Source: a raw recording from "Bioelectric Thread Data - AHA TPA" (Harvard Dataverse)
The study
Fibrin threads seeded with human iPSC-derived cardiomyocytes (WTC-GCaMP6f line) and 5% cardiac fibroblasts, meant to carry excitation between pieces of heart tissue. The archive compares fabrication conditions; RPMI/B27 culture here is inferred from file names.

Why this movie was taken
One of repeated trials on one thread, unpaced or paced at 0.5-2 Hz, so not an independent sample. Four panels show one field. Top: voltage-dye camera (di-4-ANEPPS), raw left, -dF/F right (0-2%), dominated by motion and vibration and not a reliable voltage readout. Bottom: GCaMP6f, raw left, dF/F right (0-15%; brighter = higher calcium). Channel identities are inferred. Trigger: 14 pulses, first at 0.28 s, then every 0.588 s (1.7 Hz); site logged as "top right". A stimulus does not imply a response. 409 frames of 20 ms, each averaged from 1 ms frames, 0-8.18 s, whole recording. 60 µm per displayed pixel (each panel 12 mm). Change is against a running baseline (2 s top, 4 s bottom), lightly smoothed, damped in dim areas. Motion is uncorrected; edge flicker can be movement, glow beside tissue scattered light. Use of a contraction blocker is not recorded.

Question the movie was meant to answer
Does calcium in the thread change over time, where, and with what relation, if any, to the stimuli?

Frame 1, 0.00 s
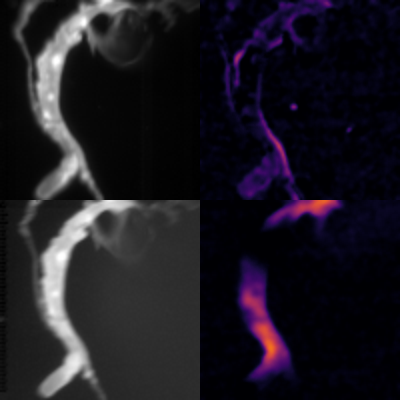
The filmed tissue is a fibrin thread populated by human iPSC-derived cardiomyocytes with a few cardiac fibroblasts. In coupled heart muscle, an action potential passes between cells through gap junctions. L-type channels let calcium in, the sarcoplasmic reticulum releases more, the myofilaments contract, and SERCA and Na/Ca exchange then clear the calcium. GCaMP6f reports that rise and fall, with some lag. The 1.7 Hz pulses test whether cells near the electrode capture and whether excitation travels along the thread, as a conducting bridge must allow.

The first pulse of the recording is still 0.28 s away, yet calcium is already raised in two places: the thread's upper end, where it leaves the field, and its middle-to-lower body, strongest just above the fork. Either the cells are firing spontaneously or pacing began before the camera did. Pacing is likelier: in companion unpaced recordings of what looks like the same thread, only one spontaneous wave appears in 8 s, and it starts mid-thread. The upper bend between the two regions is bright in raw GCaMP but shows no rise, so indicator-bearing tissue is present there but not in the same phase. Two separate active sites, or one wave already past the bend, could both explain this; one frame cannot decide. The stubby lower branch is also mostly quiet. In the voltage-dye panel, signal hugs the thread's edges, which suggests movement rather than depolarization.

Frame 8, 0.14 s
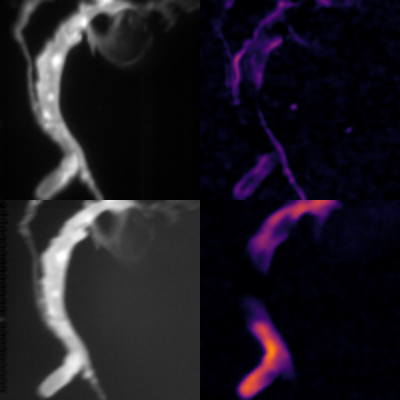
Calcium is travelling down the thread as two successive waves, which makes independent pacemaker sites less likely. The later wave's front advances from the upper end around the bend, recruiting cells that were low at the start. Ahead of it, calcium falls in the mid-thread from above downward while the earlier wave passes the fork and fills the stubby branch to its tip, so that branch was late rather than silent. The upper end has dimmed only slightly, as expected if reuptake is slower than release.

The front and the receding tail each cover roughly 2.5 mm in 0.14 s, a little under 2 cm/s, slower than the roughly 5 cm/s reported for stem-cell-derived cardiomyocytes [PMC9031673]; weak coupling or incomplete recovery could explain this. At the start the two fronts lay about 10 mm apart, implying beats nearly 0.6 s apart if speed is uniform. That is close to the 0.588 s pulse interval, as expected if the pulse train was already running before the recording. Voltage-dye signal remains edge-bound, probably movement.

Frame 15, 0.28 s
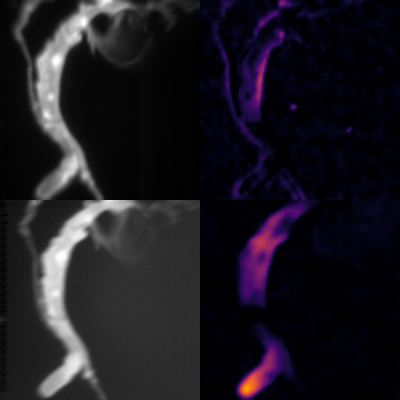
The later wave keeps recruiting cells down the thread, while the earlier one ends in the stubby branch. The front advances from the bend into the mid-thread by a little over 2 mm in 0.14 s, or about 1.7 cm/s. It follows roughly 1 mm behind the falling calcium of the preceding beat, so the cells have little time at low calcium before firing again; this would fit incomplete recovery slowing conduction, though weak coupling remains possible. The fork clears while calcium in the branch tip climbs to its peak at about 0.24 s, as expected where excitation arrives last. That peak is the highest calcium signal anywhere in the thread so far, slightly above the region over the fork.

At the upper end, calcium has fallen almost to baseline as reuptake catches up. The first recorded pulse falls on this frame, too recent for a response to be judged, but it reaches tissue that may be excitable again.

A small patch in the bend rises less than its neighbours. It coincides with a bright spot in raw GCaMP, probably a cell clump with high static fluorescence. Voltage-dye signal strengthens along the bend's inner margin beside the wave, probably contraction.

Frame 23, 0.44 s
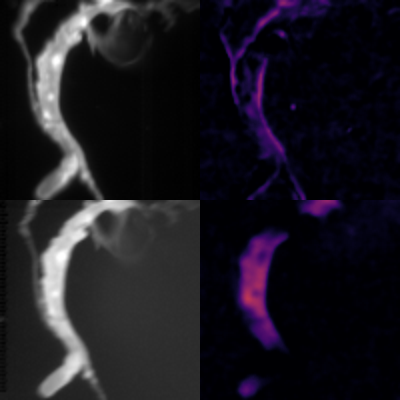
A new beat enters at the thread's upper end while the previous one is still in transit. Calcium starts to rise there at about 0.38 s, roughly 0.1 s after the pulse, and has strengthened by 0.44 s. That end lies toward the logged electrode, so capture is plausible, with the delay covering conduction and GCaMP6f lag; the cells actually excited by the pulse may lie beyond the field, where the thread continues. One beat cannot by itself separate capture from an ongoing rhythm.

The preceding wave runs down to just above the fork, covering about 3 mm. Its front nearly stalls at 0.32-0.36 s about 2 mm above the fork, slips past first along the thread's inner margin, and then the next millimetre of tissue rises almost together. The receding calcium of the earlier beat hesitated at the same place at 0.24-0.28 s. Two waves pausing at one site suggest a local feature, such as a poorly coupled boundary or a narrow conducting path, rather than a slow stretch of unrecovered tissue. Behind the front, reuptake clears the upper bend, and calcium in the branch tip falls steeply.

The voltage-dye edge signal extends down the thread alongside the wave, consistent with travelling contraction.

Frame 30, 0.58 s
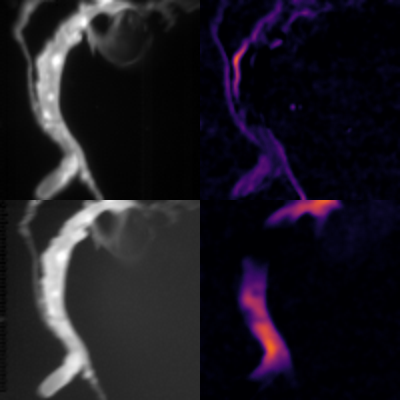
The travelling beat crosses the fork while the new beat spreads from the upper end toward the bend, so the thread again carries two waves at once. The leading calcium front covers about 2.5 mm in 0.14 s and enters the base of the stubby branch at roughly 0.52 s, just as the tip clears its previous transient. It slows to about 1.5 cm/s through the fork, from just over 2 cm/s on its approach. The fork probably loads the front, because a narrow strand must depolarize two outlets. At this moment calcium is highest just above the fork, as at 0 s, though the branch tip reached at least as high a level when its own turn came at about 0.24 s. The lower thread and branch as a whole thus show larger transients than the upper bend, suggesting a regional difference in cell content, calcium release or static background fluorescence.

The new front advances about 2 mm, and the upper end is still brightening 0.2 s after onset, so local calcium release is slow or staggered among cells. Reuptake has cleared the bend ahead of it. Capture remains undecided until later pulses.

Edge-bound voltage-dye signal shifts to the bend's outer margin, and signal spreads over the branch before its calcium rises. Pulling by neighbouring contraction probably causes this; true depolarization would also come first, but this panel cannot separate them.

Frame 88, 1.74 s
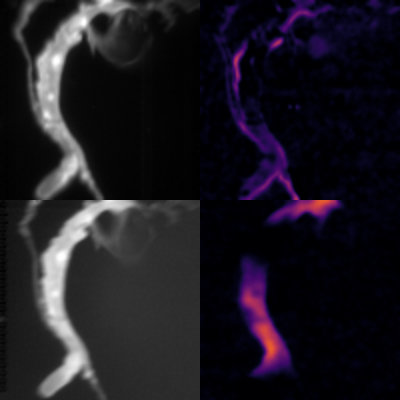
The thread has settled into a repeating pattern of one conducted beat per pulse. Between 0.58 and 1.74 s it completed two cycles, and calcium now occupies the same regions as before: the upper end is rising while the preceding wave enters the branch. Both moments fall about 0.29 s after a pulse, and the upper end again begins to rise roughly 0.1 s after the 1.46 s pulse. This phase-locking favours capture. A spontaneous rhythm near 1.7 Hz would look similar, but the companion unpaced recordings show nothing close to that rate. The pattern at 0 s also fits this phase, so the train was probably already driving the thread when recording began.

Each beat takes about 0.8 s to run from the upper end to the branch tip, so the next starts before it finishes. The front again pauses about 2 mm above the fork and then jumps ahead. Calcium stays low between beats for about as long there as elsewhere on the thread, so short recovery does not single this site out; a local coupling or geometric step explains it better. Similar calcium amplitudes give no sign of alternans. Voltage-dye edges still track movement.

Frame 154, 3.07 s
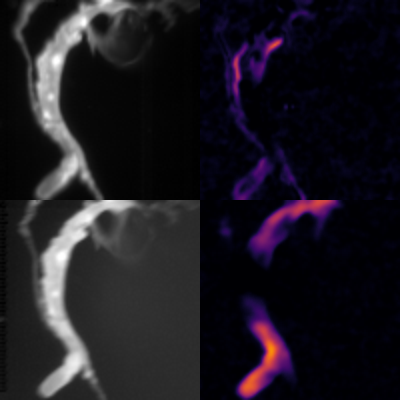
The thread keeps conducting one beat per pulse, with no dropped beat or change of route across two more cycles. Calcium at 3.07 s, 0.44 s after the 2.63 s pulse, nearly matches 2.49 s, at the same delay after the pulse before. The upper end again begins to rise roughly 0.1 s after the 2.63 s pulse, while the previous beat fills the stubby branch. Repeated phase-locking strengthens the case for capture.

The front again pauses about 2 mm above the fork, then moves on faster. Two spots in the bend and mid-thread rise less than their neighbours, each matching a bright raw-GCaMP clump. This supports static fluorescence diluting the signal rather than silent cells.

A knot on the thin side strand fires on its own. Its GCaMP signal climbs from about 2.70 s within some 0.15 s, then holds a plateau through two cycles' worth of activity in the main thread, and by 3.07 s the rise is spreading up the strand. The raw indicator itself brightens by about 3% without the strand shifting, so this is probably a calcium transient in cells not coupled to the paced thread, rather than movement.

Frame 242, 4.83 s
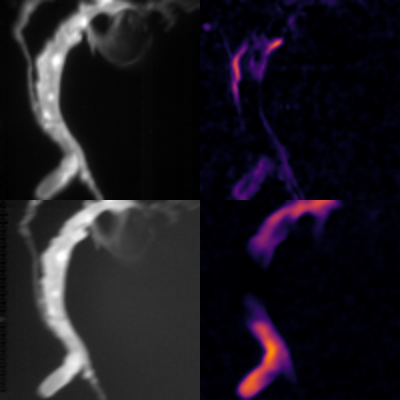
The thread holds a steady conducting rhythm through three more cycles, with no sign of conduction failure or fatigue. Calcium at 4.83 s, 0.43 s after the 4.40 s pulse, nearly matches 3.07 s at the same delay. Because these beats are an odd number of cycles apart, a strong beat-to-beat alternation should have shown as a mismatch, and the consecutive beats at 4.25 and 4.83 s also match. Release and reuptake therefore appear balanced each cycle, although the running baseline could hide slow drift in resting calcium.

The upper end is rising again by 4.53 s, about 0.13 s after its pulse, so timing still favours capture. The front again pauses at the site above the fork and then speeds up as before.

The side strand's event proves to be a travelling wave. Calcium spreads from the knot up the strand to the edge of the field by about 3.5 s, covering roughly 1.8 mm at about 0.25 cm/s, several times slower than the main thread, and the strand is clear again by about 4.3 s. The knot stays quiet at 4.25 and 4.83 s, so it ignores the pulses that drive the thread. Such slow spread suggests very weakly coupled or sparse cells.

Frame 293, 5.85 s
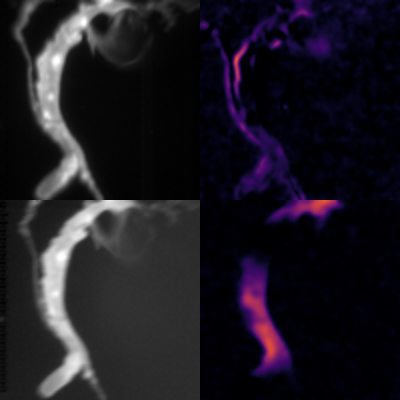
The thread still carries one beat per pulse, unchanged in route or strength. Calcium at 5.85 s, 0.28 s after the 5.57 s pulse, nearly matches the preceding beat at 5.27 s, so release and reuptake remain balanced, with no sign of alternans. The upper end is quiet at 5.63 s and rising by 5.71 s, again about 0.1 s after its pulse, which favours capture.

That end stays detectably raised for roughly 0.45-0.5 s of each 0.59 s cycle, leaving cells little time at low calcium. Such a short rest may slow the whole thread. It does not explain the slow step above the fork, where the front pauses until about 5.65 s and then runs on at roughly 2 cm/s: calcium rests about as long there as elsewhere. The earlier tail draws further ahead because the front is held at that step while the tail has already passed it. The beat that fills the branch tip by 5.41 s probably began with the 4.40 s pulse, about 1 s from pulse to tip. The voltage-dye signal repeats its switch between the bend's inner and outer margins, probably cyclic bending.

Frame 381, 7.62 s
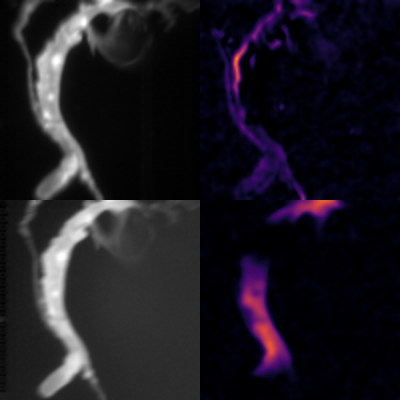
The thread is still conducting one beat per pulse after three more cycles, with no dropped beat or loss of calcium amplitude. Calcium at 7.62 s, about 0.29 s after the 7.34 s pulse, closely matches both 5.85 s and the preceding beat at 7.04 s, so release and reuptake stay balanced and neither comparison suggests alternans. The upper end is quiet at 7.40 s and rising by 7.48 s, so capture remains the likelier reading.

At 7.34 s the new front lies only about 1 mm behind the earlier calcium tail. By 7.40 s the gap is about 2 mm, because the front is held at the step above the fork while the tail runs on; past the step the front also moves at about 2 cm/s. Measured in time rather than distance, the low-calcium interval between beats is much the same all along the thread. A fixed weak link or a change in geometry therefore fits this local slowing better than incomplete recovery does, although calcium only approximates electrical recovery.

A separate tissue fragment some 3 mm beyond the thread's upper end brightens once in this interval, from about 5.9 s, and fades by about 6.8 s. Like the side strand, it probably fires independently and is not captured by the pulses.

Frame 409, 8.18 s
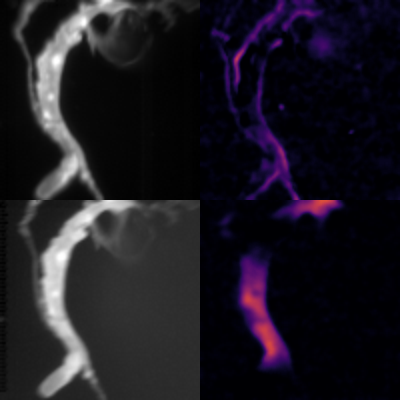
The thread finishes the recording as a slow conductor, still following each stimulus with one travelling calcium wave. The fourteenth and last pulse falls at 7.92 s; the upper end is quiet at 8.00 s and rising by 8.08 s, the usual delay. The front at 8.18 s sits about 0.4 mm short of its 7.62 s position, as expected because this frame falls about 0.03 s earlier after its pulse. Across all 14 pulses the arrival time varies by less than a frame, a lock that favours capture, though recording ends before a missed pulse could show what the thread does undriven.

The preceding wave again pauses at the step above the fork, reaches roughly 2 cm/s after 8.00 s, then slows near the fork. Meanwhile the branch tip peaks and clears, completing the beat ahead. The same pause on every beat marks a fixed local feature of the thread.

The side-strand knot fires again from about 7.65 s, roughly 5 s after its first event and at a different pulse phase, and calcium again creeps up the strand by 8.0-8.2 s. The same origin, direction and slow spread as before make an independent, slow pacemaker in poorly coupled cells likelier than movement.

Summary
The fibrin thread acts as one coupled strip of cardiomyocytes. Excitation presumably passes through gap junctions, each cell releases calcium, and reuptake clears it before the next beat. GCaMP6f shows waves entering at the upper end, where the thread leaves the field, rounding the bend, crossing the fork and ending in the stubby branch's tip. Waves were already in transit at 0 s, before the first recorded pulse at 0.28 s. From then on, every one of the 14 pulses was followed by one wave at the upper end about 0.1 s later.

Transit to the branch tip took about 0.8 s, or nearly 1 s counted from the pulse, longer than the 0.59 s cycle, so successive waves shared the thread (0.44, 1.74, 5.85 s). Fronts mostly moved at 1.5-2 cm/s, with a brief pause about 2 mm above the fork on each beat. No beat was dropped and amplitudes showed no alternans. A thin side strand and a separate fragment fired rarely and on their own. The voltage-dye panel mainly followed edges, probably cyclic contraction, so depolarization itself was not established.

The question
The movie clearly shows that calcium changes over time and where: it travels from the upper end to the branch tip (0.00-0.58 s). It also keeps a 1:1 phase lock with the pulses: 1.74 and 5.85 s, both about 0.28 s after a pulse, nearly match, and arrival times vary by less than a frame. This movie alone cannot prove capture, because it has one rate and no pause, and the pattern at 0 s already fits the phase. Companion recordings of what looks like the same thread make capture very likely. At 1.2 and 1.3 Hz it also follows one-to-one with nearly the same delay, and is likewise already in phase at 0 s, so pacing evidently began before each recording. Unpaced, it made only one wave in each of two 8 s recordings, starting mid-thread and spreading both ways. It remains one thread.

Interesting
1. Every front pauses about 2 mm above the fork, then the next millimetre rises almost together. Calcium rests about equally long everywhere, and the pause persists, somewhat shorter, in the companion 1.2 and 1.3 Hz recordings. In one unpaced recording a spontaneous wave took about 0.4 s to cross this site. A fixed weak link or narrow path is therefore likelier than incomplete recovery, although the whole thread does conduct about a fifth faster at 1.2 Hz, so recovery matters modestly overall. I am confident of the site, less so of its structure. Connexin-43 staining and sectioning there would test it.

2. Calcium transients are larger in the lower thread than in the bend, largest in the branch tip and just above the fork. Cells there may release more calcium, but these regions are also dimmer at rest, so static fluorescence elsewhere could dilute dF/F. I am confident of the location and unsure of the meaning. Ratiometric calcium imaging and cardiomyocyte counts along the thread would separate these.

3. The side-strand knot fires at about 2.70 and 7.65 s, and its calcium creeps up the strand at roughly 0.25 cm/s, out of step with the thread. The raw indicator brightens and the strand does not visibly shift, so an independent slow pacemaker in poorly coupled cells is likely; cell type is unknown. A longer recording at higher magnification, with a contraction blocker and cell-type staining, would decide.

